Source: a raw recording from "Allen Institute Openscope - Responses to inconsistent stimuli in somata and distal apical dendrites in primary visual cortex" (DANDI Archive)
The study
Mice were habituated to head-fixation on a running disc and to repeating, consistent visual stimuli. Inconsistent events were then introduced over imaging sessions, with two-photon calcium imaging of pyramidal cell bodies or distal apical dendrites of layer 2/3 or layer 5 in primary visual cortex. The collection (50 sessions, 13 mice) was made to ask how somata and dendrites respond to pattern-violating stimuli and whether this changes with experience.

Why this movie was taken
It is one excerpt of one session, not chosen for what it shows, and may be uneventful. Awake male mouse 408021 (Cux2-CreERT2;Camk2a-tTA;Ai93, 96 days old), session 2 of 3; layer 2/3 cell bodies, 175 µm deep. One grey panel shows GCaMP6f, brighter when calcium rises with activity. Squares flow leftward (temporal to nasal) at 50 degrees/s throughout; from 18.9 to 22.9 s, 25% of them reverse direction. Running velocity is 0 throughout; mean pupil diameter goes from 0.70 mm in the first 2 s to about 0.45 mm. 160 frames, 0 to 47.58 s, about 0.3 s apart, each averaging 9 raw frames, so faster changes are blurred. Pixels 0.781 µm (field about 387 by 390 µm). Motion-corrected by the authors, edges cropped, lightly smoothed, fixed contrast, gamma 0.8; no bleaching correction; possibly rotated or mirrored.

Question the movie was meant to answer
Does fluorescence of layer 2/3 cells change during the clip, in which cells and when, and does any change relate to the inconsistent flow?

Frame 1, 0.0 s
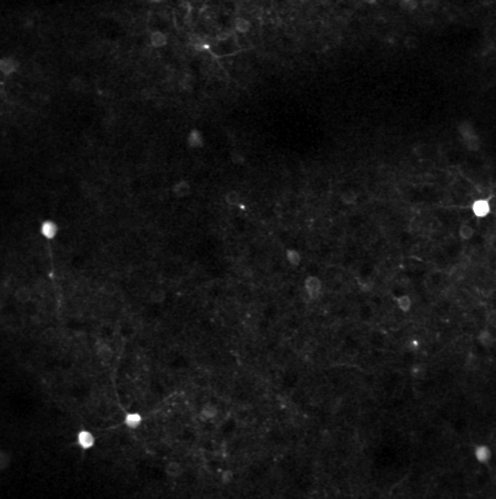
Layer 2/3 pyramidal neurons of primary visual cortex receive feedforward visual input from layer 4 and thalamus, feedback from higher areas, and shaping by local inhibition. When one spikes, voltage-gated channels admit calcium, GCaMP6f binds it and brightens, then fades over a few hundred milliseconds as calcium is cleared. The reversal at 18.9 s will test whether any cells signal motion that violates the established flow, either as a mismatch response or simply because they prefer the opposite direction.

For now the flow is consistent, and the mouse is still with a wide pupil, suggesting arousal. Most labelled somata are dim rings, because the indicator fills the cytoplasm and is kept out of the nucleus, as expected in healthy cells at low calcium. Five somata are far brighter and look filled, and several show dendrites leaving the cell body. They may be firing, but steady high expression with indicator in the nucleus would look the same, so one frame cannot decide. Small bright spots are probably processes crossing the focal plane, and the faint mottling between cells is neuropil, with unlabelled somata as dark holes. The broad dark band in the upper part is probably the shadow of a surface blood vessel, so cells there may be under-detected.

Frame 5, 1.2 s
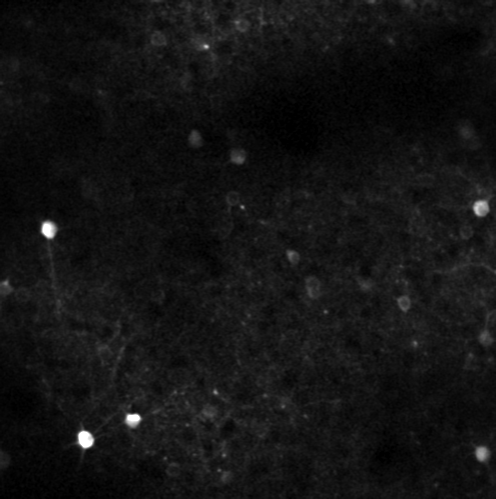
Individual layer 2/3 neurons are turning their firing up and down independently while the flow stays consistent. The brightest cell, at the edge of the imaged field beside the vessel shadow, dims steadily over the interval and its dendrites fade with it, as expected when a burst ends and calcium is pumped out. Meanwhile the isolated bright neuron on the opposite side brightens by 0.6 s along with its long dendrite, which has begun to fade again by 1.2 s. A nearly invisible soma just below the vessel shadow starts to rise at 0.9 s and is clear by 1.2 s, so it has probably just begun spiking.

Neighbouring dim rings hold nearly steady, which argues against a focus shift. High expression alone therefore cannot explain at least two of the bright somata: their calcium is changing. These opposite, staggered changes fit sparse cortical firing, perhaps driven by squares crossing separate receptive fields or by internal state. They cannot be violation responses, and they set the baseline variability for judging the reversal.

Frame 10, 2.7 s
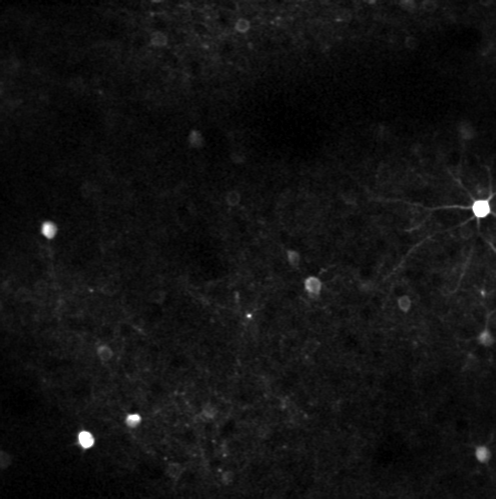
Layer 2/3 neurons keep firing in brief, separate bouts under unchanged flow, and the strongest belongs to the neuron at the edge of the imaged field beside the vessel shadow. It stays moderate through 2.4 s, then by 2.7 s its soma saturates and dendrites light up all around it. Soma and branches brighten within one 0.3 s frame, so it probably fired a burst whose spikes backpropagated and opened dendritic calcium channels; the averaging cannot show where calcium rose first.

Earlier, at 1.8 s, the central ring-shaped soma brightens abruptly and stays up, suggesting continued spiking. The neuron below the edge cell lights its dendrites in the same frame, peaks at 2.1 s and decays. Dendrites of the brightest lower neuron also flare at 1.8 s, then fade by 2.7 s. This near-coincidence could reflect shared input or chance.

The soma below the vessel shadow is nearly dark again by 1.8 s, confirming a short transient. Large responses therefore occur without any violation.

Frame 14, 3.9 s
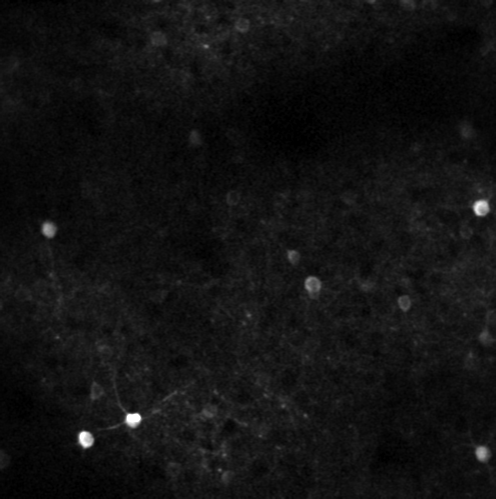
Activity is passing from one layer 2/3 neuron to others as the edge cell's burst ends. Its dendrites fade sharply by 3.0 s and are barely visible by 3.3 s, while its soma dims slowly and is still bright at 3.9 s. Thin dendrites generally clear calcium faster because they have more membrane per volume, though the soma's initial saturation also hides its early decay.

The central ring-shaped neuron brightens again at 3.3 s with its proximal dendrites, then fades by 3.9 s. At 3.6 s the inner of the two paired lower neurons lights its dendrites, which are stronger at 3.9 s, suggesting continued spiking. Its close neighbour dims slightly, so proximity does not make them fire together. One dendrite passes near that neighbour, but this shows no connection.

At 3.0 s a branched process flares with no soma of its own in view, then fades. The bright central spot also fades after 3.3 s. Both are probably dendrites of active neurons outside this plane. The flow is still consistent, so none of this is a violation response.

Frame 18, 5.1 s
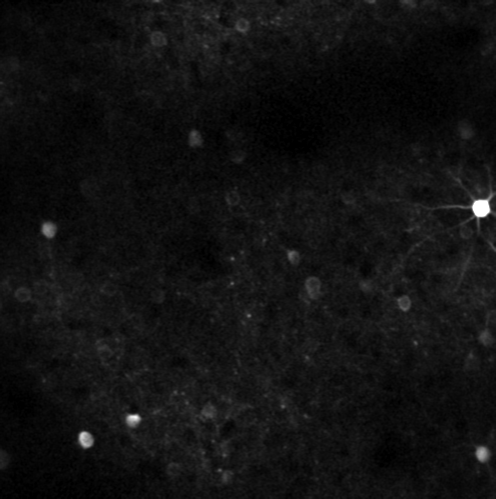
The edge neuron fires a second strong burst under unchanged flow, about 2 s after its first. Its soma stays moderate through 4.5 s, then nearly saturates at 4.8 s as dendrites light up around it. Both are brighter still at 5.1 s, so spiking probably continues beyond one frame. Squares re-entering its receptive field, or internal state, could drive this repetition. A single burst from this cell during the reversal would therefore be weak evidence of a violation response.

Other neurons are recovering. The inner paired neuron loses its dendritic signal by 4.5 s while its soma dims more slowly, repeating the dendrite-before-soma decay. The central ring-shaped neuron returns gradually to a dim ring, with its nucleus dark again.

Below it, a bright spot with a thin process flares at 4.2 s and is nearly gone by 4.8 s, probably a dendrite of an out-of-plane neuron. The faint soma below the vessel shadow, first active at 1.2 s, rises again at 4.5 s and weakens by 5.1 s, suggesting another small, brief bout of spiking. A separate soma at the shadow's margin rises slightly at 4.8 to 5.1 s.

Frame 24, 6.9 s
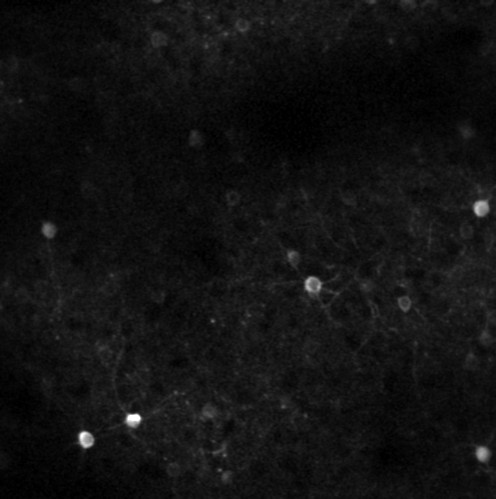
The edge neuron recovers while a central layer 2/3 neuron starts a burst under unchanged flow. The edge cell's dendrites fade sharply by 5.4 s, but its soma stays near saturation until about 5.7 s and is still bright at 6.9 s. That tail probably reflects a large calcium load being cleared, perhaps with residual spiking. No third burst has come about 2 s after its second, so a regular rhythm looks less likely.

The central neuron is a dim ring through 6.6 s, then its soma and branching dendrites light up within one frame at 6.9 s, probably from a burst backpropagating into the dendrites. Its nucleus stays darker than its cytoplasm, as expected if the indicator is excluded.

The inner paired neuron dims to 6.0 s, rises at 6.3 s and shows clear dendrites by 6.9 s. Its neighbour brightens only at 6.9 s, alongside the central cell. Shared input could explain this, but one coincidence cannot exclude chance.

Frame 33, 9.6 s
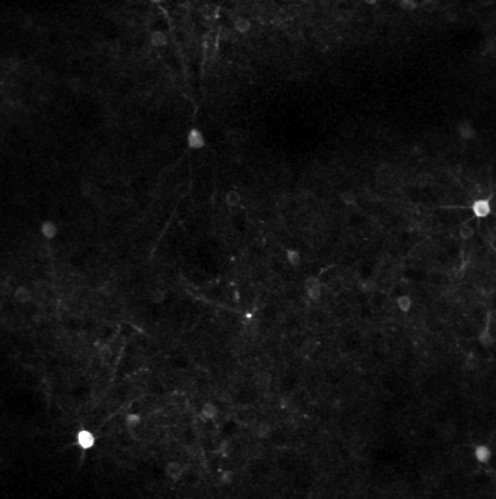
Several layer 2/3 neurons become active together after a lull, still under unchanged flow. Between 9.0 and 9.6 s the outer paired neuron saturates, a neuron at the vessel shadow's margin lights long dendrites, and the edge neuron starts its third strong burst. A bright spot with a process also flares, probably a dendrite of an out-of-plane cell. Shared visual drive or a brief network state could synchronise them. Focus drift is unlikely, since dim rings hold steady and the inner paired neuron keeps fading. This clustering precedes any violation, so synchrony during the reversal would not by itself be a mismatch signal.

The central neuron's burst was brief: its dendrites are nearly gone by 7.2 s and it is a dim ring by 7.8 s. The inner paired neuron relights its dendrites at 7.8 s, suggesting renewed spiking, then decays gradually. It is dim when its neighbour bursts, further evidence that the pair is not tightly coupled. The edge cell's unequal gaps, about 2 s and then over 4 s, also argue against a fixed rhythm.

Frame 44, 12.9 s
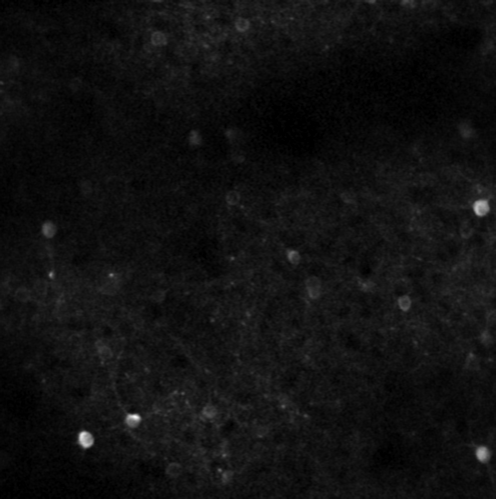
The shared bout breaks up, and its members recover at different rates under unchanged flow. The vessel-margin neuron loses its dendritic signal by 10.2 s and its soma fades to faint by 12.9 s, fitting one brief bout followed by calcium clearance. The outer paired neuron also loses its dendrites by 10.2 s and its soma falls to about half by 11.1 s, but it brightens again at 11.4 s and slightly at 12.6 s. Its bright soma at 12.9 s therefore probably reflects renewed, weaker spiking as well as slow clearance.

The edge neuron is the most persistent: its dendrites peak at 9.9 s, are bright again at 10.8 s, and its soma stays near saturation to about 11.7 s before declining. Staggered endings and restarts suggest that any common input at 9.6 s did not set how long each cell fired.

The inner paired neuron brightens at 12.9 s with a thin process leaving its soma, probably a new bout, while its neighbour decays, so the pair again acts separately. Small spots around a dim soma flare at 11.7 s and are mostly gone by 12.3 s, perhaps dendrites or axonal boutons of other cells.

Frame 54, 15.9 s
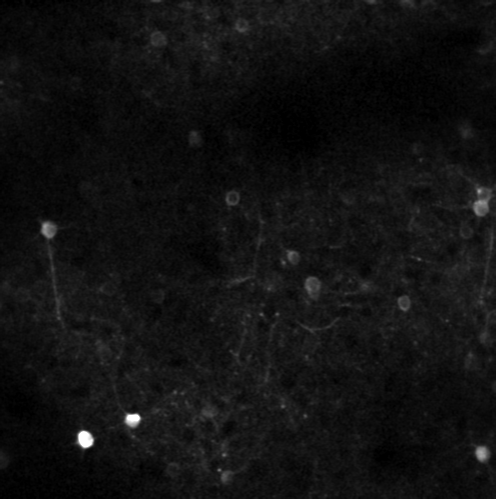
Two overlapping bouts recruit layer 2/3 neurons before any violation. The outer paired neuron dims to 13.5 s, rises at 13.8 s and saturates by 14.1 s, and its dendrites are clear again at 15.3 s, suggesting repeated bursts. A process farther away lights at both times, so it is probably that cell's dendrite leaving and re-entering the plane. The inner paired neuron fades until 14.4 s, then brightens with its dendrites at 14.7 s, about 0.9 s after its neighbour, so the pair overlaps but starts separately. The central neuron rises in that same 14.7 s frame, peaks at 15.3 s with short dendrites and is fading by 15.9 s.

At 15.9 s the isolated neuron lights its long dendrite, a ring-shaped soma below the vessel shadow brightens, and a soma appears beside the dimmer edge cell. Several dendrites without visible somata join, implying out-of-plane neurons are active too. Other dim rings stay steady, arguing against a large focus shift. Shared visual input or a brief network state could explain this, 3 s before the reversal.

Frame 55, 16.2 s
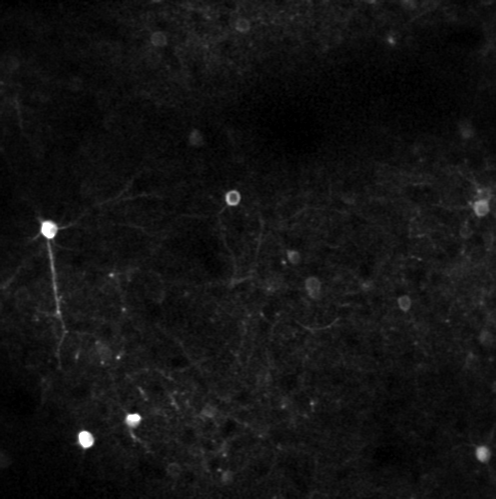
The isolated neuron escalates from modest activity to a strong burst, still 2.7 s before the reversal. Its soma nears saturation within one 0.3 s frame, and several thin dendrites that were barely visible light up around it. Its long dendrite, already faintly lit at 15.9 s, brightens and can now be followed through a fork roughly 80 µm from the soma to about 110 µm. Backpropagating spikes opening calcium channels along the arbor could explain this, perhaps helped by local dendritic input, but averaging hides where calcium rose first.

The ring-shaped neuron below the vessel shadow also brightens strongly, with thin dendrites and a dark nucleus, so its calcium rise shows mainly in cytoplasm. Scattered spots and short processes light up between the isolated neuron and the lower pair, probably dendrites crossing the plane.

The bout is not uniform: the edge cell holds its moderate level, the soma beside it dims, and a dendrite below them fades, while dim rings elsewhere hold steady. Shared drive to a subset remains plausible, without any violation.

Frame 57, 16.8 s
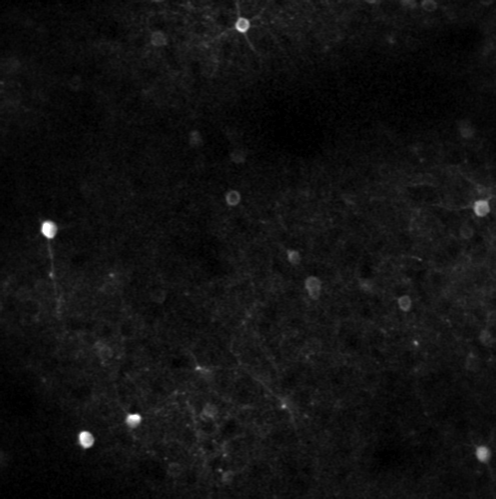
Activity moves to a neuron on the far side of the vessel shadow as the isolated cell's burst ends, about 2 s before the reversal. The far-side neuron stays a dim ring through 16.5 s. By 16.8 s its cytoplasm and at least four radiating dendrites light up, probably from a burst that backpropagated, while its nucleus stays darker.

The isolated neuron's thin branches and the region beyond its dendritic fork fade by 16.5 s and are lost by 16.8 s. Its thicker trunk dims more slowly and its soma stays near saturation, fitting faster calcium clearance in thin branches. The ring-shaped neuron below the shadow dims too, without visible dendrites.

The central neuron, which had faded from its 15.3 s peak, brightens again for one frame at 16.5 s. Only one half of its elongated outline changes, suggesting two abutting somata of which one is active. Two spots with thin processes near the lower pair strengthen by 16.8 s, probably out-of-plane dendrites. This staggered turnover argues against one synchronous event.

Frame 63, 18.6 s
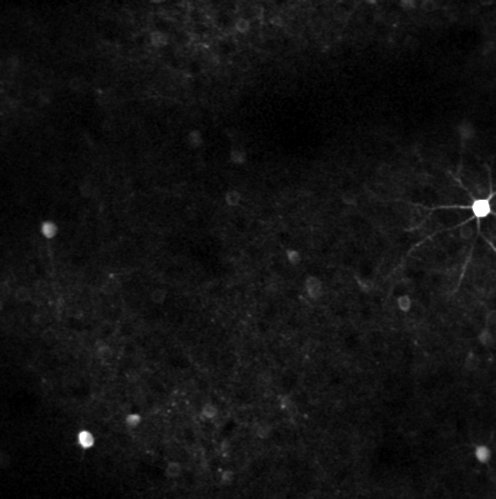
The edge neuron fires another strong burst just before the reversal, under still-consistent flow. Its soma is moderate through 18.0 s, rises slightly at 18.3 s with faint dendrites, then saturates at 18.6 s as branching dendrites light up around it, one traceable for roughly 90 µm. Backpropagating spikes probably opened dendritic calcium channels, as in its earlier bursts. Because the rise begins before 18.9 s, the reversal cannot have triggered it, yet its slow decay will spill into the reversal and could be mistaken for a response.

Most other participants in the previous bout recover. The far-side neuron largely loses its dendrites by 17.1 s and is a dim ring by about 18 s, fitting one brief burst. The isolated neuron dims gradually, and the ring-shaped cell below the shadow returns to baseline. The inner paired neuron fades mainly after 18.0 s, while its outer neighbour rises from 17.7 s, peaks at 18.3 s and is already dimming at 18.6 s, probably after renewed spiking, so the pair again diverges.

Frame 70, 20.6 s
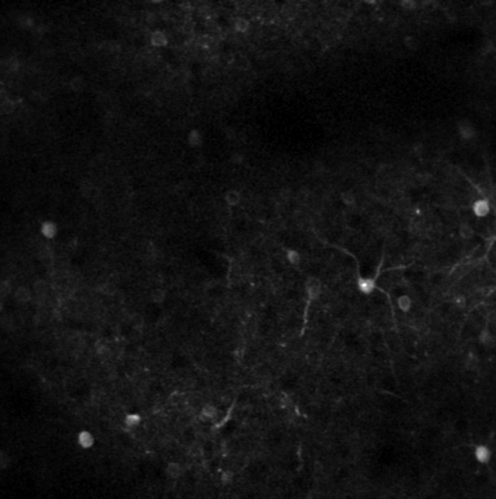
The reversal evokes no population-wide response, but single layer 2/3 neurons begin to brighten within about 0.6 s. At 18.9 and 19.2 s the main change is recovery of the edge neuron: its dendrites fade quickly and its soma leaves saturation, so its burst does spill into the violation. The outer paired neuron dims too. At 19.5 s the soma beside the edge cell flares for two frames, as it did at 15.9 s. A dim ring-shaped soma across the vessel shadow also rises, to about three times its resting level by 19.8 s, and stays raised to 20.3 s.

A neuron between the elongated central profile and the edge of the imaged field is faint through 20.0 s, begins to show dendrites at 20.3 s, then brightens about fivefold with at least four dendrites by 20.6 s, probably from a backpropagating burst. Dendrites entering from outside the field join at 20.3 s and strengthen. Others without clear somata flare near the lower neurons. A process below the elongated profile also lights, but the profile barely brightens, so ownership is uncertain. Dim rings elsewhere stay steady.

Mismatch input or reversed squares reaching receptive fields could drive this, but similar clusters at 9.6 and 15.9 s preceded any violation.

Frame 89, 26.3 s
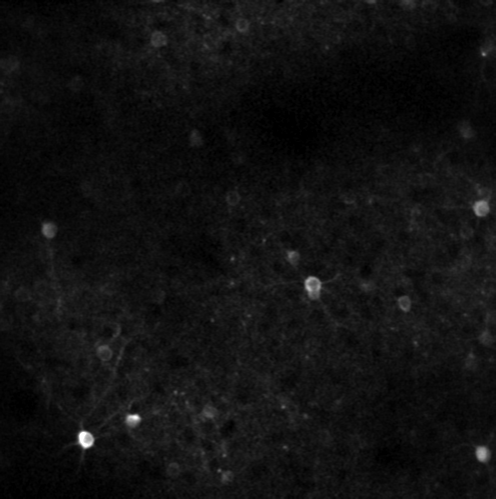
The reversal's cluster spreads before it collapses, and the plane quiets through the return to consistent flow. At 20.9 s the edge neuron fires another full burst, saturating with dendrites all around it through 21.2 s. In the same frame the upper half of the elongated central profile brightens and an otherwise almost invisible soma between the isolated neuron and the centre rises more than threefold. The inner paired neuron follows at 21.2 to 21.5 s. By 21.5 s the neuron beside the profile is nearly dark and most dendrites have faded, while the edge soma decays over several seconds.

The ring-shaped soma across the vessel shadow stays above rest, with repeated peaks to 21.8 s, and is at baseline again by 23.3 s. Its activity tracks the reversal best, though one trial cannot show tuning. The edge neuron burst repeatedly beforehand, so its burst is weak evidence for mismatch.

No cluster marks restoration at 22.9 s; the edge neuron rises modestly at 23.6 s and the inner paired neuron at 24.2 s. At 26.3 s the outer paired neuron nears saturation with radiating dendrites, a ring-shaped soma above it appears, and the profile's upper part forms a bright ring with thin dendrites, supporting two abutting somata. This late grouping resembles earlier bouts more than an offset response.

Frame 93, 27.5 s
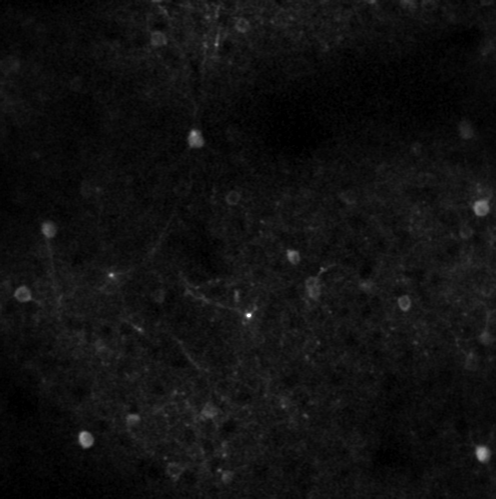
The grouped bout at 26.3 s ends fast, and a different set of neurons takes over within about 1 s, still under consistent flow. The outer paired neuron loses most of its dendritic signal by 26.6 s while its soma dims slowly. Its inner neighbour, also bright at 26.3 s, falls back sooner, so this time the pair overlapped but differed in recovery. The elongated profile and the ring-shaped soma are dim by 26.9 s, when the small soma beside the profile brightens modestly.

The vessel-margin neuron starts rising at 27.2 s; by 27.5 s its soma is clearly brighter and processes extend away on both sides, probably from a burst that backpropagated. A soma near the isolated neuron also rises at 27.2 s. At 27.5 s a bright spot with a branching dendrite and several separate processes flare together, probably belonging to out-of-plane neurons.

Dim rings hold steady, arguing against refocusing. Coming over 4 s after restoration, this looks more like ongoing shared drive or network state than an offset response.

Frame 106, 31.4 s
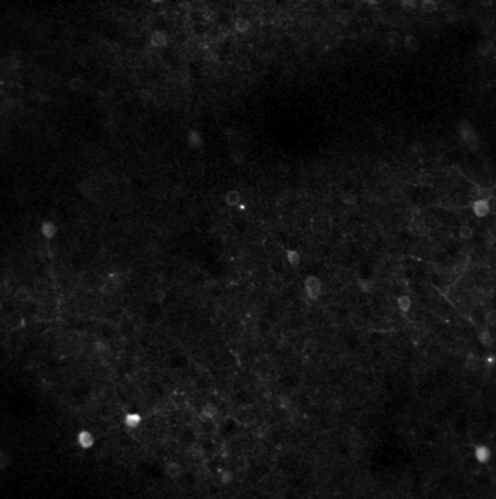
The inner paired neuron fires in repeated strong bouts more than 5 s after consistent flow returned. Its dim soma brightens sharply at 28.1 s and dendrites light up in at least three directions, probably from backpropagating spikes. The dendrites fade at 28.4 s, relight at 28.7 s and are mostly lost by 29.3 s while the soma remains bright, so two bursts follow each other within 0.6 s, again with faster dendritic clearance. A dendrite relights at 30.2 s, and the soma brightens again at 30.5 s.

The outer neuron brightens at 28.1 and 30.8 s too, so this pair, often independent earlier, can rise together. Intermittent shared input is plausible; the dendrite running toward the neighbour does not show a connection.

The vessel-margin neuron is faint without its processes by 28.1 s, indicating a brief bout. At 29.3 s a soma between the edge neuron and the vessel shadow brightens about fourfold with two dendrites. From 30.2 s thin dendrites are lit around the edge neuron while its soma stays at its resting level, so they probably belong to other cells. At 31.4 s separate dendrites and two bright spots flare nearby, probably from out-of-plane cells. This continuing turnover gives no sign of a distinct response to the reversal.

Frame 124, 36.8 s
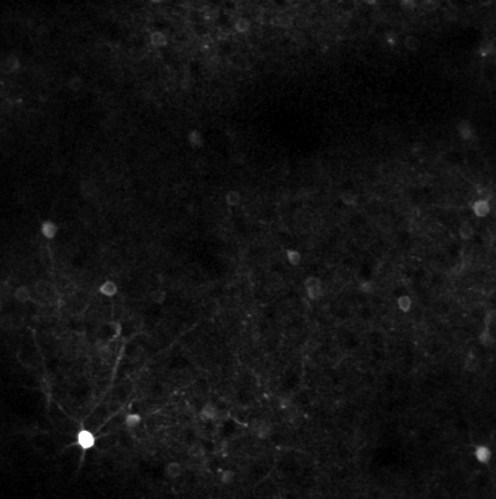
The outer paired neuron fires one of its most extensive bursts, about 14 s after consistent flow returned. Smaller rises at 32.9 and 34.7 s decay over about 1 s. At 36.8 s its soma then goes from moderate to saturated within one frame and several dendrites light up, one traceable for roughly 80 µm, probably because a strong spike burst backpropagated through much of the arbor. A dendrite passes close to the inner neuron. That cell burst with its dendrites at 31.7 s and again at 34.4 s, almost together with its neighbour, but barely brightens at 36.8 s, so the pair joins in one bout and diverges in the next.

A ring-shaped soma between the pair and the isolated neuron is nearly invisible through 36.5 s and clear by 36.8 s, so at least one other cell joins.

An earlier group, at 34.1 to 34.4 s, includes a ring-shaped soma near the isolated neuron, a bright central spot with branches, probably an out-of-plane dendrite, and the soma between the edge neuron and the vessel shadow. Dendrites beside the edge neuron light at 34.1 s while its soma stays at rest, so they are probably not its own. Most of this is gone by 35.0 s. Grouped activity thus keeps recurring with different members long after the reversal, favouring ongoing drive or network state over a violation response.

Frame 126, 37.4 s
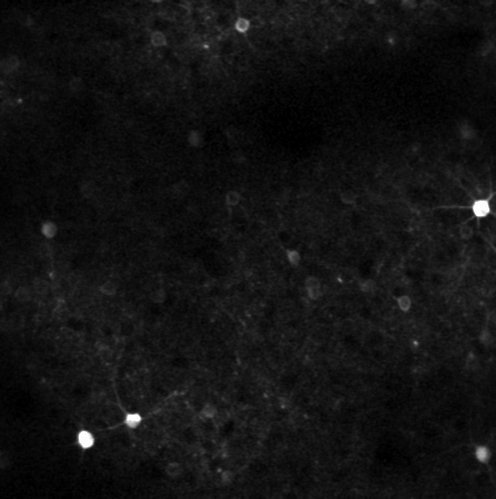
The grouped bout spreads to neurons across the plane, about 14 s after consistent flow returned. At 37.1 s the edge neuron goes from moderate to saturated within one frame and lights at least five dendrites, two traceable for 90 µm or more, probably as a strong spike burst backpropagated. By 37.4 s its distal branches have largely faded while the soma stays saturated, again fitting faster calcium clearance in thin dendrites. The far-side neuron brightens in the same 37.1 s frame with short dendrites and a dark nucleus.

The outer paired neuron is recovering: its dendrites fade at 37.1 s and are mostly gone by 37.4 s. Only then does its inner neighbour brighten and light dendrites, so the pair fires in sequence, about half a second apart. The ring-shaped soma that joined at 36.8 s is nearly gone, suggesting few spikes.

Dim rings elsewhere hold steady. Such a strong burst under restored flow again makes the edge cell's firing during the reversal weak evidence for mismatch.

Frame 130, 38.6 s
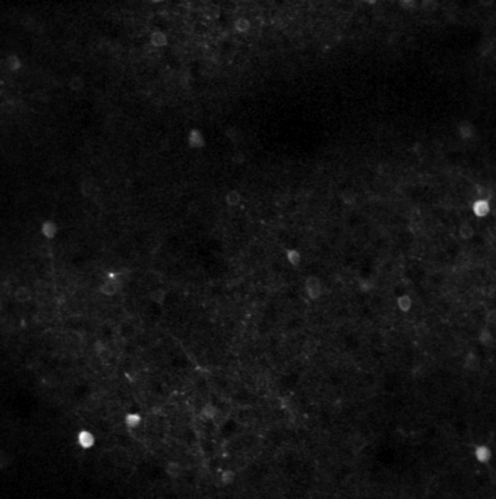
The bursting neurons recover while a weaker, mostly dendritic wave of activity follows, about 15 s after consistent flow returned. The far-side neuron is nearly back to a dim ring by 37.7 s, suggesting few spikes. The edge neuron loses nearly all its dendritic signal in that frame, while its soma falls slowly and is below saturation by 38.6 s. The inner paired neuron's dendrites fade over about 0.6 s and its soma then dims; its outer neighbour, with the larger calcium load, stays brighter.

At 38.0 s thin processes light up across the central and lower tissue, with a compact bright spot between the isolated neuron and the centre. Most processes weaken by 38.3 s, but the spot persists. A ring-shaped soma beside it becomes clearer by 38.6 s, so the spot may be its dendrite, or one from an out-of-plane cell. The vessel-margin neuron also brightens about threefold by 38.3 s, with only a faint process above its soma, so it probably spiked less than at 9.6 or 27.5 s. This staggered handover again fits ongoing network activity rather than a lasting violation response.

